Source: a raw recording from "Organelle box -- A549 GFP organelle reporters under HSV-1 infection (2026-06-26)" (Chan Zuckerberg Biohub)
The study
Live human lung adenocarcinoma cells (A549), each well carrying one GFP-tagged organelle marker, are left uninfected or given mCherry-tagged herpes simplex virus 1 (HSV-1) at MOI 3 and imaged by spinning-disk confocal.

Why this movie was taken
It is one of 32 infected fields (wells B4, C4) with the ACTB marker; 9 uninfected fields (well A4) are the control. The collection pairs organelle reporters with infection; nobody chose this field for what it shows. Top left: GFP-tagged ACTB (actin cytoskeleton), maximum projection that may not span the whole cell depth. Top right: label-free phase, one plane. Bottom left: the virus's mCherry, which fills infected cells, one plane. Bottom right: Hoechst (DNA), one plane. Seven frames, 3 h apart, 0 to 18 h after virus was added; 0.352 µm per pixel. Cells can move, divide or detach unseen between frames. Fluorescence is shown at fixed contrast with gamma 0.7, and the brightest parts can saturate; bleaching, drift and focus are uncorrected. Fields of one well may overlap and are not independent replicates.

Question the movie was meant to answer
What, if anything, changes in the actin reporter, cell shape, viral mCherry signal and nuclei over 18 h after virus is added, compared with uninfected cells?

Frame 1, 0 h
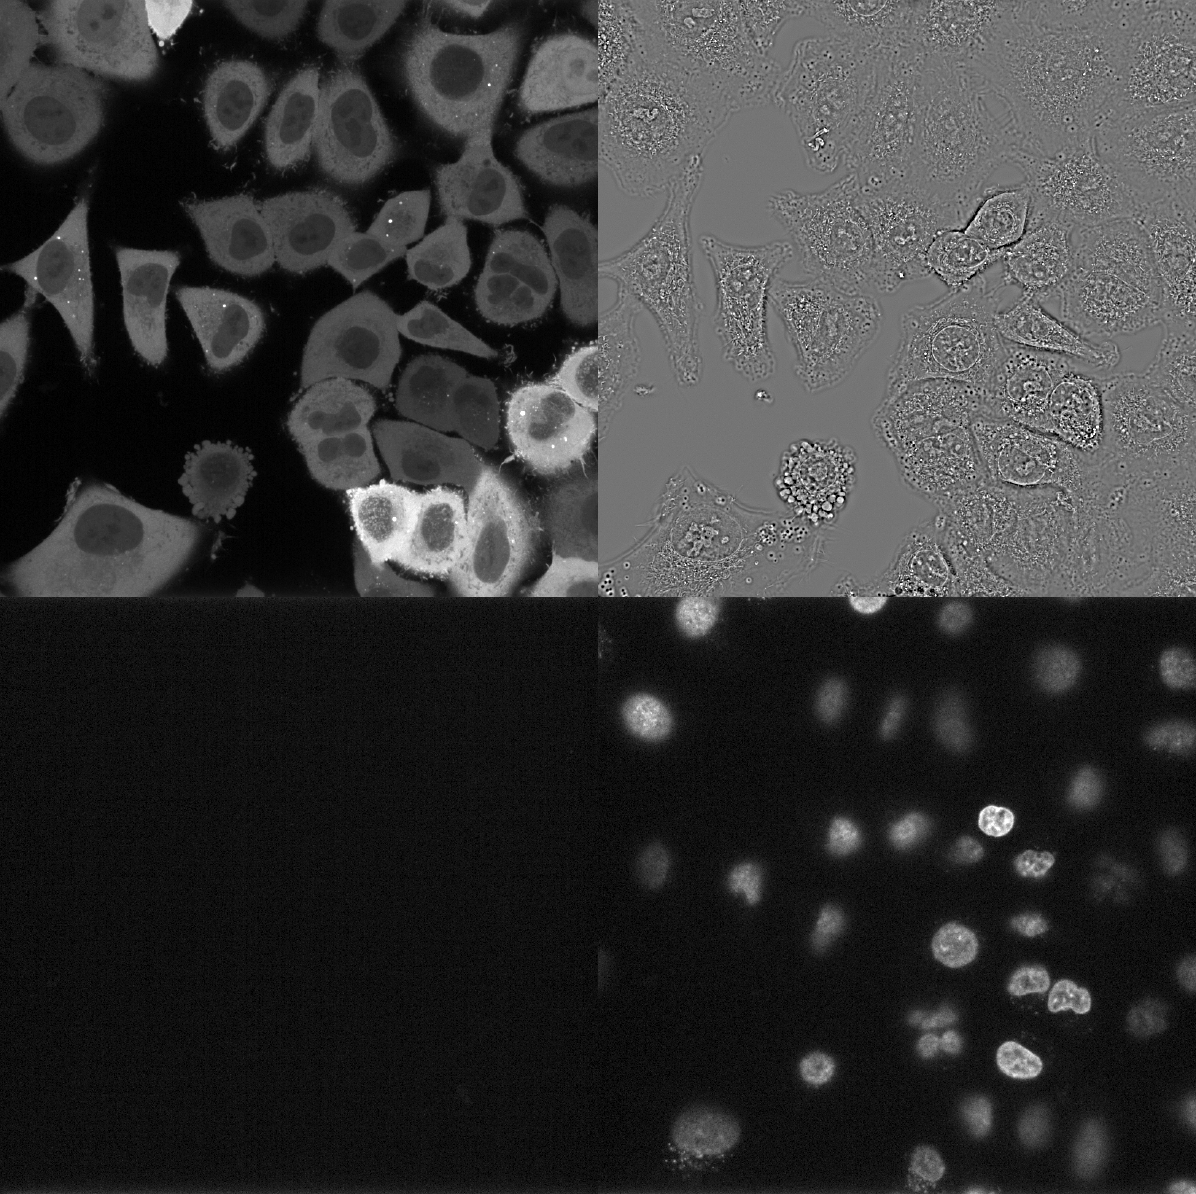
These are A549 lung epithelial cells, in which actin cycles between soluble monomers and filaments that support the cortex, protrusions and attachment to the substrate. HSV-1 must enter through this cortex and deliver its DNA to the nucleus, where its genes are transcribed in waves and its genome is copied. mCherry made from the viral genome should therefore mark cells in which infection has advanced to gene expression, and the experiment asks whether actin, cell shape and nuclei then change.

At 0 h the cells look like a pre-infection baseline. No cell shows mCherry above background, as expected before viral proteins are made, so this says nothing about which cells have taken up virus. Most cells are spread and polygonal or spindle-shaped, with gaps between groups. ACTB-GFP is mostly diffuse in the cytoplasm and dimmer in nuclei, with few obvious stress fibres, so much of the reporter is probably monomeric or in unresolved filaments. A few neighbouring cells express far more of it and show fine surface spikes, probably filopodia or retraction fibres. Hoechst shows mostly interphase nuclei, several of them lobed or fragmented-looking. One rounded cell is covered in blebs but keeps a whole, uncondensed nucleus, so it may be re-spreading after division or detachment rather than dying; at 0 h, viral damage is an unlikely cause.

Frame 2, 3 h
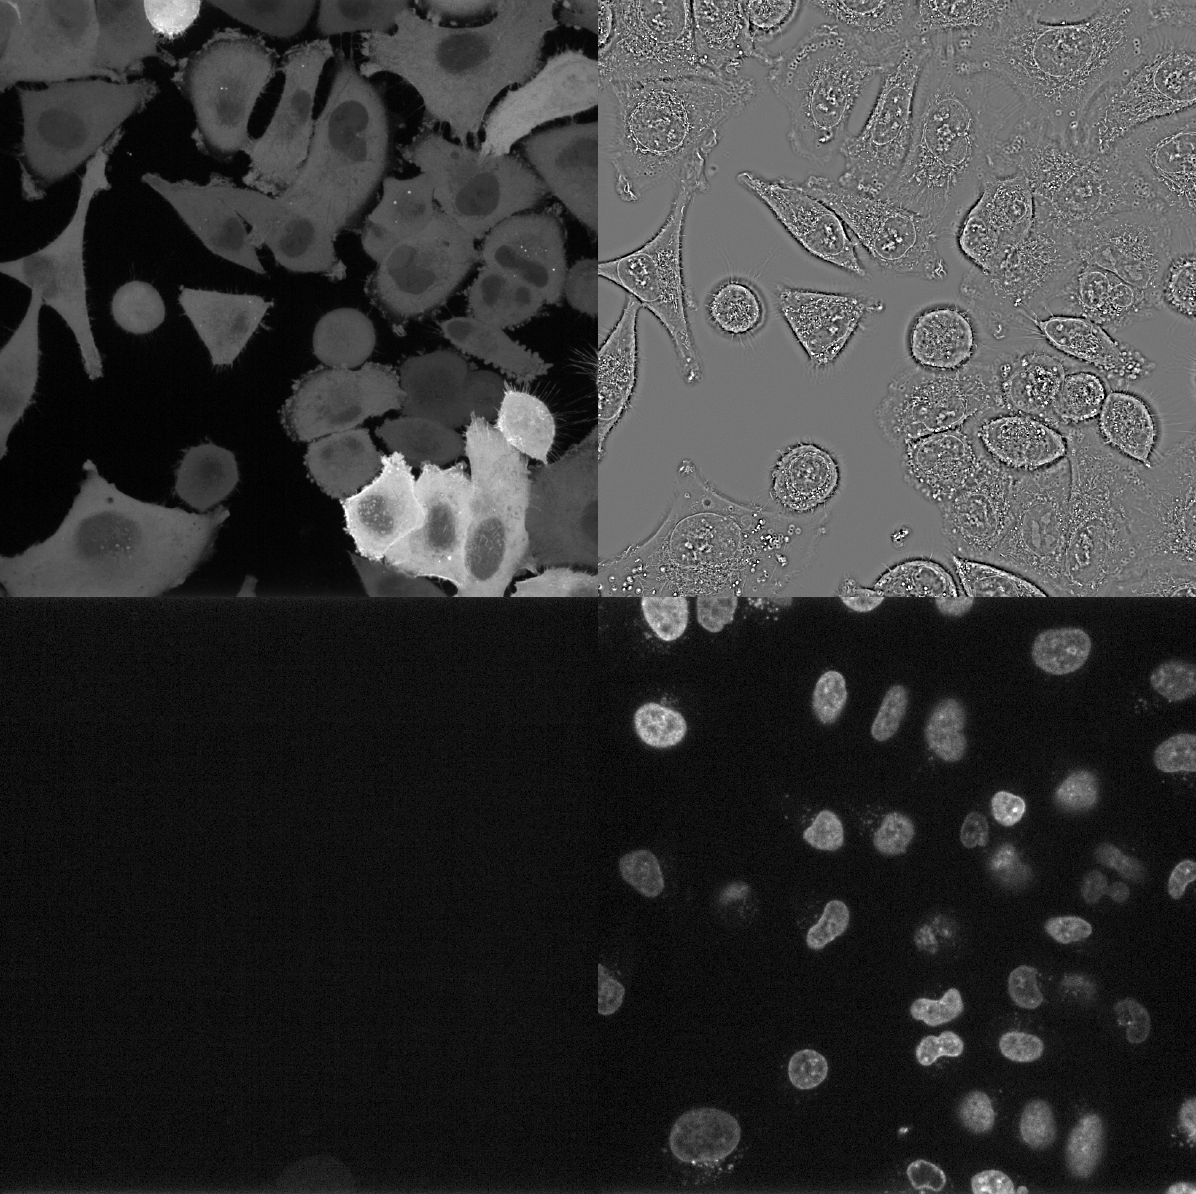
Viral gene expression is probably just beginning in one cell at the lower edge of the field, where mCherry rises barely above background. Hoechst outlines the rim of this cell's nucleus, perhaps an early sign of chromatin displacement, though one focal plane cannot establish that. All other cells remain mCherry-negative, which does not mean they are uninfected, since the reporter needs time to be made and mature.

Several mCherry-negative cells have rounded up, including one spindle-shaped and one polygonal cell that were well spread at 0 h. A strong ACTB expresser has contracted too, leaving long thin retraction fibres. Rounding implies weakened adhesion and higher cortical tension. In three uninfected fields nearly all cells stay spread over these 3 h, which favours an early effect of the virus or its inoculum over handling common to all wells; mitotic entry could still explain single cells. Other cells have kept or extended broad, ruffled, spiky margins, although a changed focal depth may make these easier to see.

The blebbing cell has become smooth and round around an intact nucleus, so its blebbing was reversible.

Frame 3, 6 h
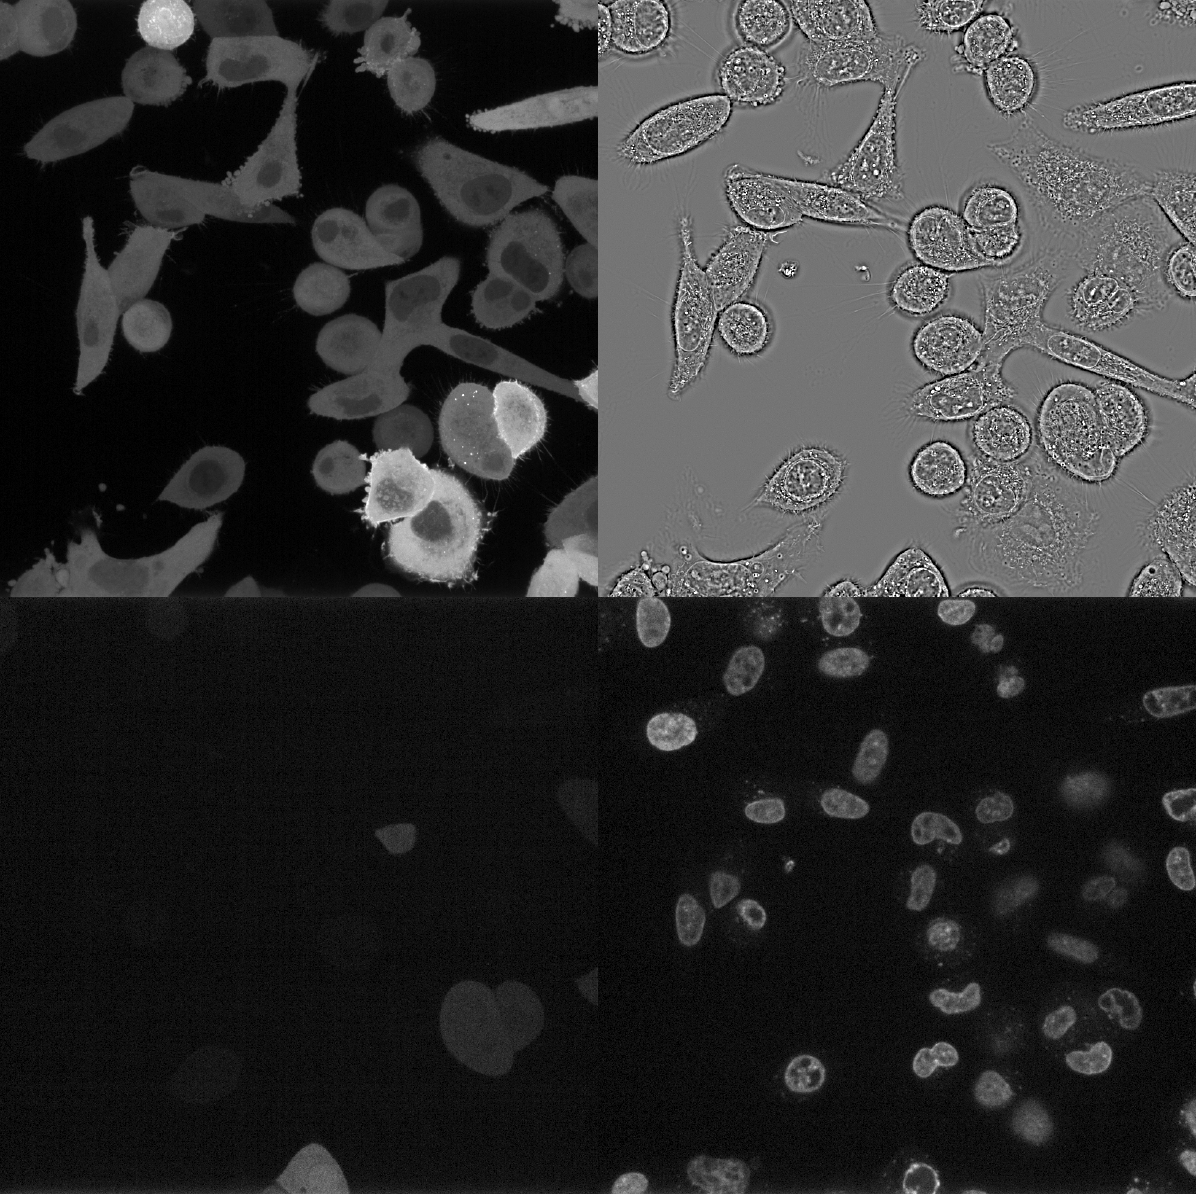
Viral gene expression is now spreading through the population, unevenly. mCherry has strengthened in the lower-edge cell and is clear in a touching pair, one of them the strong ACTB expresser that contracted by 3 h, and in a small cell higher up; several others are barely above background. This staggering probably reflects differences in virus dose and entry time.

Infected nuclei are being reorganised: the lower-edge cell and some faintly positive cells show Hoechst confined to a rim or surrounding dark spaces. In other HSV-1 work, growing replication compartments push host chromatin outward (PMC6832731), so the rim seen at 3 h now looks more convincing.

Meanwhile, many cells have withdrawn broad margins and become round, teardrop or spindle-shaped, opening gaps: the area covered by ACTB-GFP falls from about 66% to 42% of the field. Many of these cells are still mCherry-negative. Uninfected fields gain cover over the same 3 h, so a general culture stress is unlikely and an effect of infection before the reporter is detectable is favoured. Several rounded cells have stayed round with interphase-like nuclei, which weakens mitotic entry as the explanation. ACTB-GFP remains mostly diffuse, with blebs or spikes on some shrinking margins, suggesting retraction without obvious actin loss.

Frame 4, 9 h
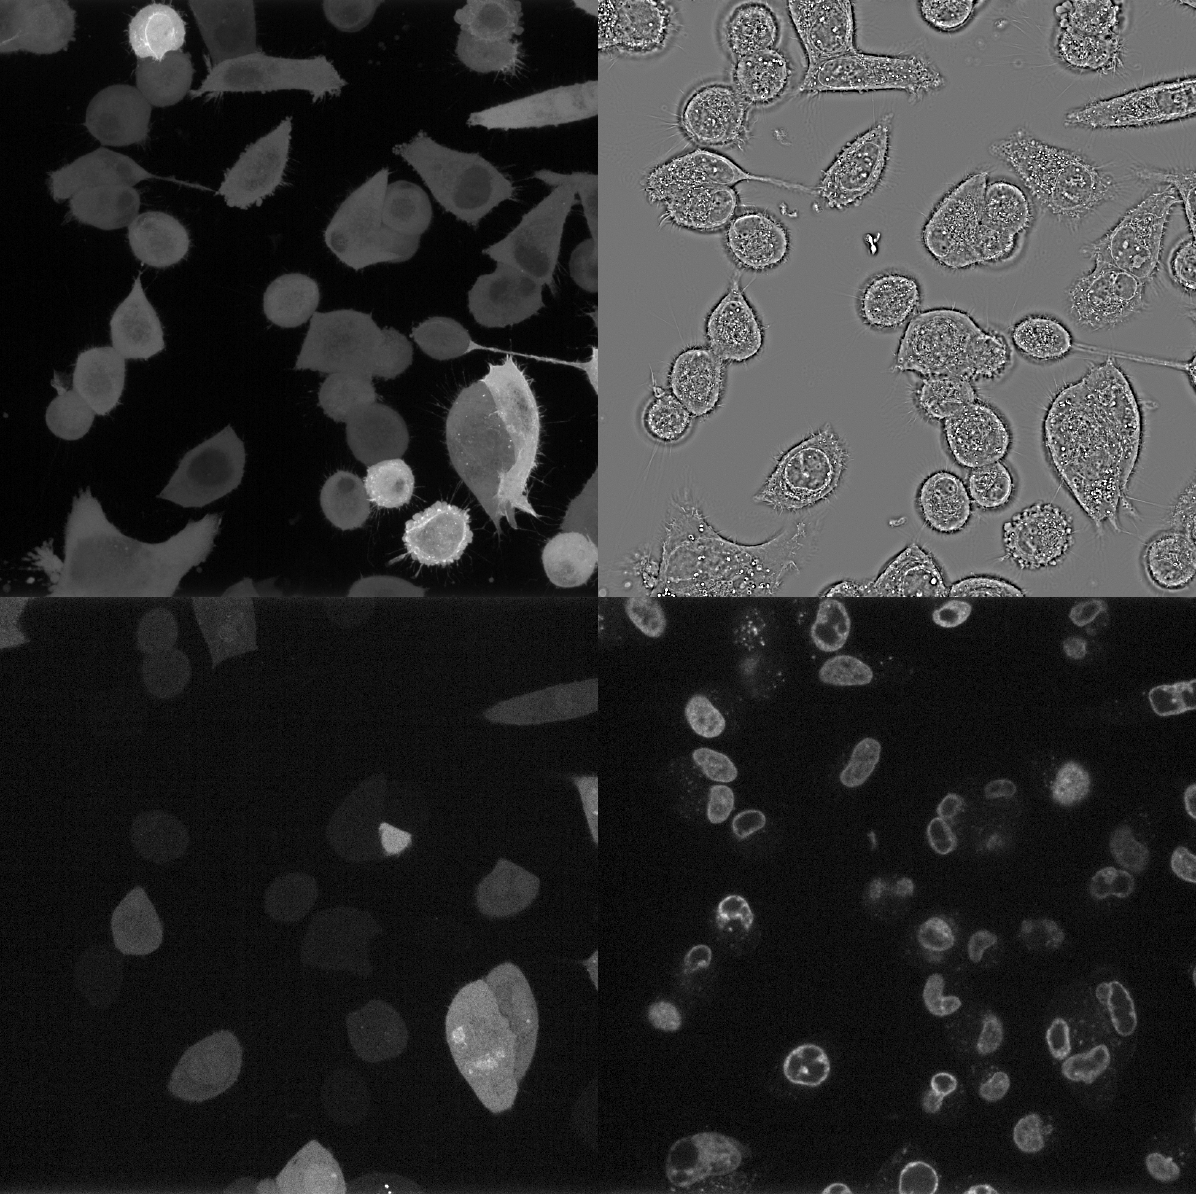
Viral gene expression has now taken hold across much of the population. mCherry is brighter in the cells that led at 6 h, and a dozen or so others have crossed detection at widely differing levels. In the touching pair, the weaker ACTB expresser has mCherry patches overlying its two nuclear profiles, suggesting local accumulation in the nuclei, possibly in replication compartments. Rim-like Hoechst around dark interiors is clearest in mCherry-positive cells, including both members of this pair, supporting chromatin displacement. The mCherry-negative, spread cell at the lower left also has a nucleus with dark spaces, so this sign alone does not identify infection.

Rounding continues but does not track mCherry: two strong, mCherry-negative ACTB expressers collapsed into spiky or blebbed balls, and a spindle cell withdrew to an oval body. A long thread still joins it to a strong ACTB expresser at the field's edge; the thread is far richer in ACTB than the oval body, so it is probably that neighbour's process or retraction fibre. By contrast, the strongly infected high expresser re-elongated along its partner with spiky ends. Its actin cortex is therefore still able to remodel, and contraction can reverse.

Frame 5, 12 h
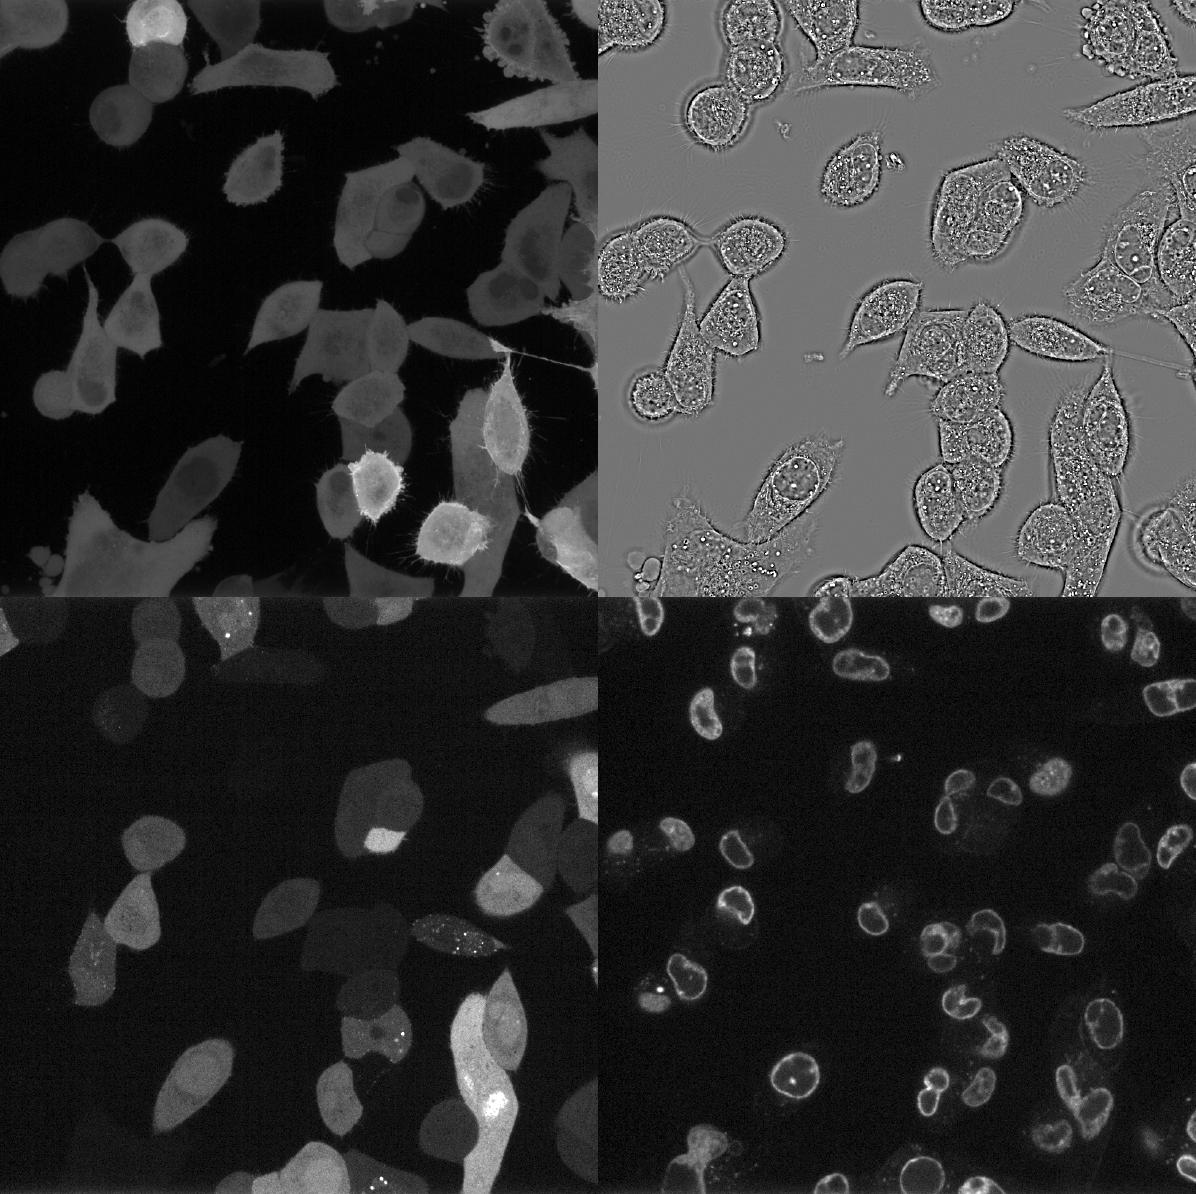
Infection has moved from a few leading cells to most of the population. Several cells that rounded while mCherry-negative or barely positive now express it, including the upper-left chain and, weakly, one collapsed strong ACTB expresser, and even the spread lower-left cell is faintly lit. This favours early infection below detection as one cause of rounding, the more so because uninfected fields go on spreading. mCherry puncta, bright at 9 h in a cell at the lower edge, now dot several more, perhaps endolysosomes or protein aggregates.

Host chromatin displacement is now widespread, in about half of the nuclei by their rim brightness. The solitary infected cell above the lower-left spread cell had Hoechst strands crossing its nucleus at 9 h; now a thin rim and a few foci remain, and the nuclear profile has grown from about 185 µm² at 6 h to 270 µm², consistent with growing replication compartments. In the touching pair's weaker ACTB expresser, the mCherry patch now overlies mainly one nuclear profile.

Contraction has partly reversed: round and oval mCherry-positive cells have become pointed or spindle-shaped, and the touching pair has elongated and begun to separate. Their spiky margins and largely diffuse ACTB-GFP suggest that infected cells still remodel actin and adhesion, without gross actin loss.

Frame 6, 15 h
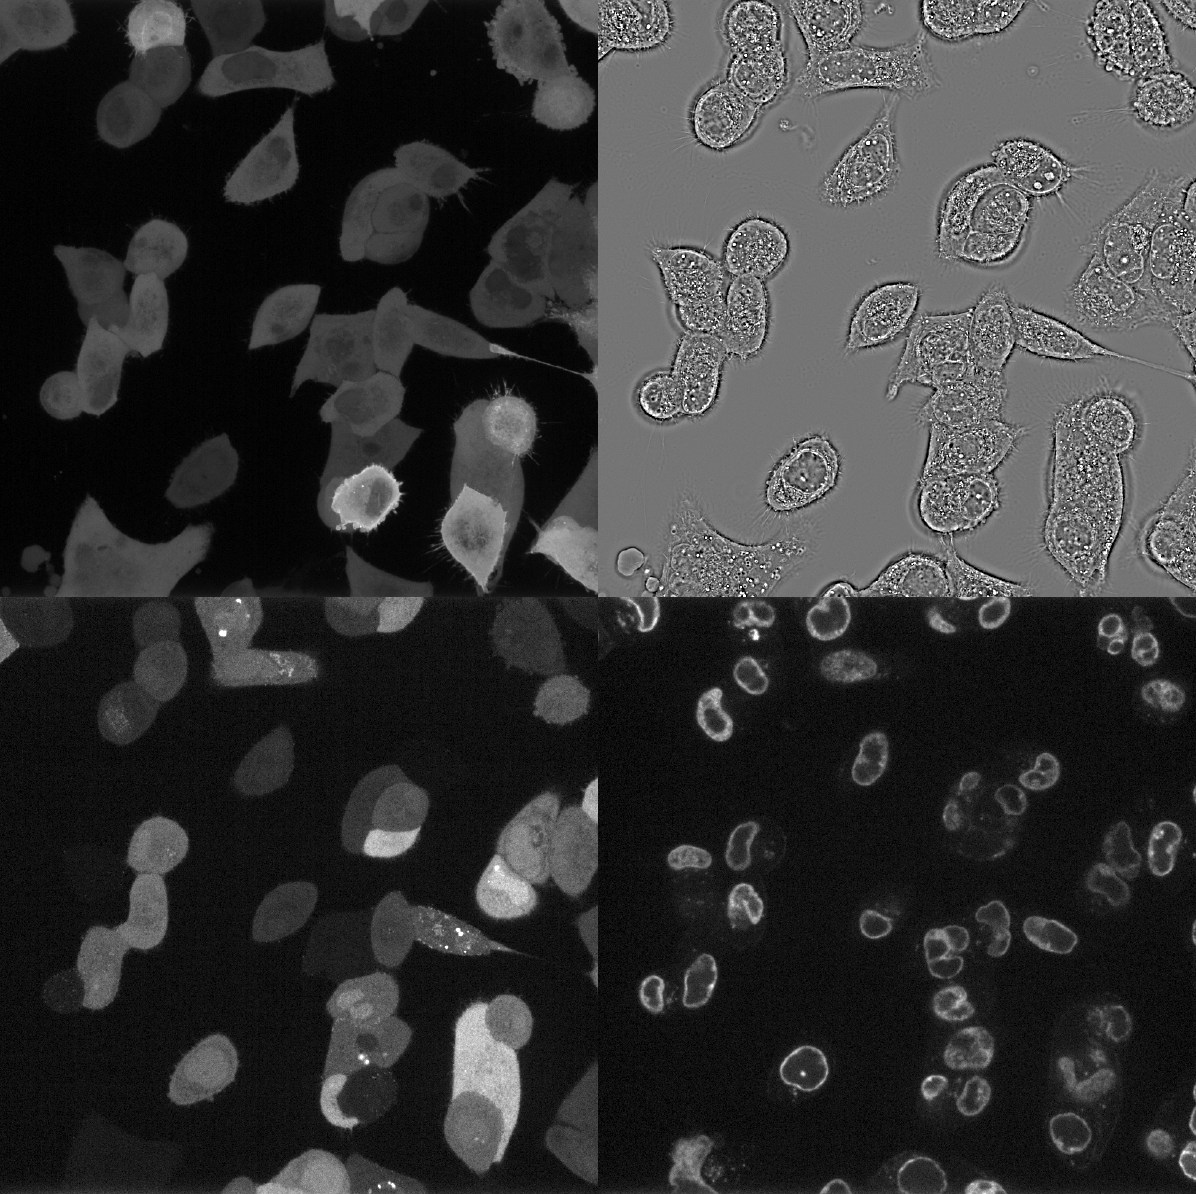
Infection now reaches nearly every cell: mCherry strengthens in the spread cell near the upper edge, the right-hand cluster and the strong ACTB expresser that had collapsed beside the touching pair. The spread lower-left cell, first faintly lit at 12 h, remains weakly positive, so its earlier nuclear dark spaces may have reflected infection after all. Puncta in the spindle cell have become larger and brighter, and a reticular mCherry patch in the spread upper cell may be a membrane compartment, perhaps Golgi or endosomes. Brighter mCherry patches now overlie nuclei in one central-column cell and one right-hand cluster cell, suggesting nuclear accumulation like that in the touching pair at 9 h.

In the touching pair's weaker ACTB expresser, the mCherry patch has dispersed and Hoechst forms irregular masses instead of rims. Its nuclear boundary may be failing late in infection, though a changed focal plane could look similar.

Shape remains dynamic. That pair's strong expresser has rounded into a spiky ball, so its elongation was temporary, and an upper-right spindle cell has also rounded. The collapsed strong expresser beside the pair has re-spread into a diamond while gaining mCherry. Actin therefore still supports both contraction and spreading, without gross ACTB-GFP loss.

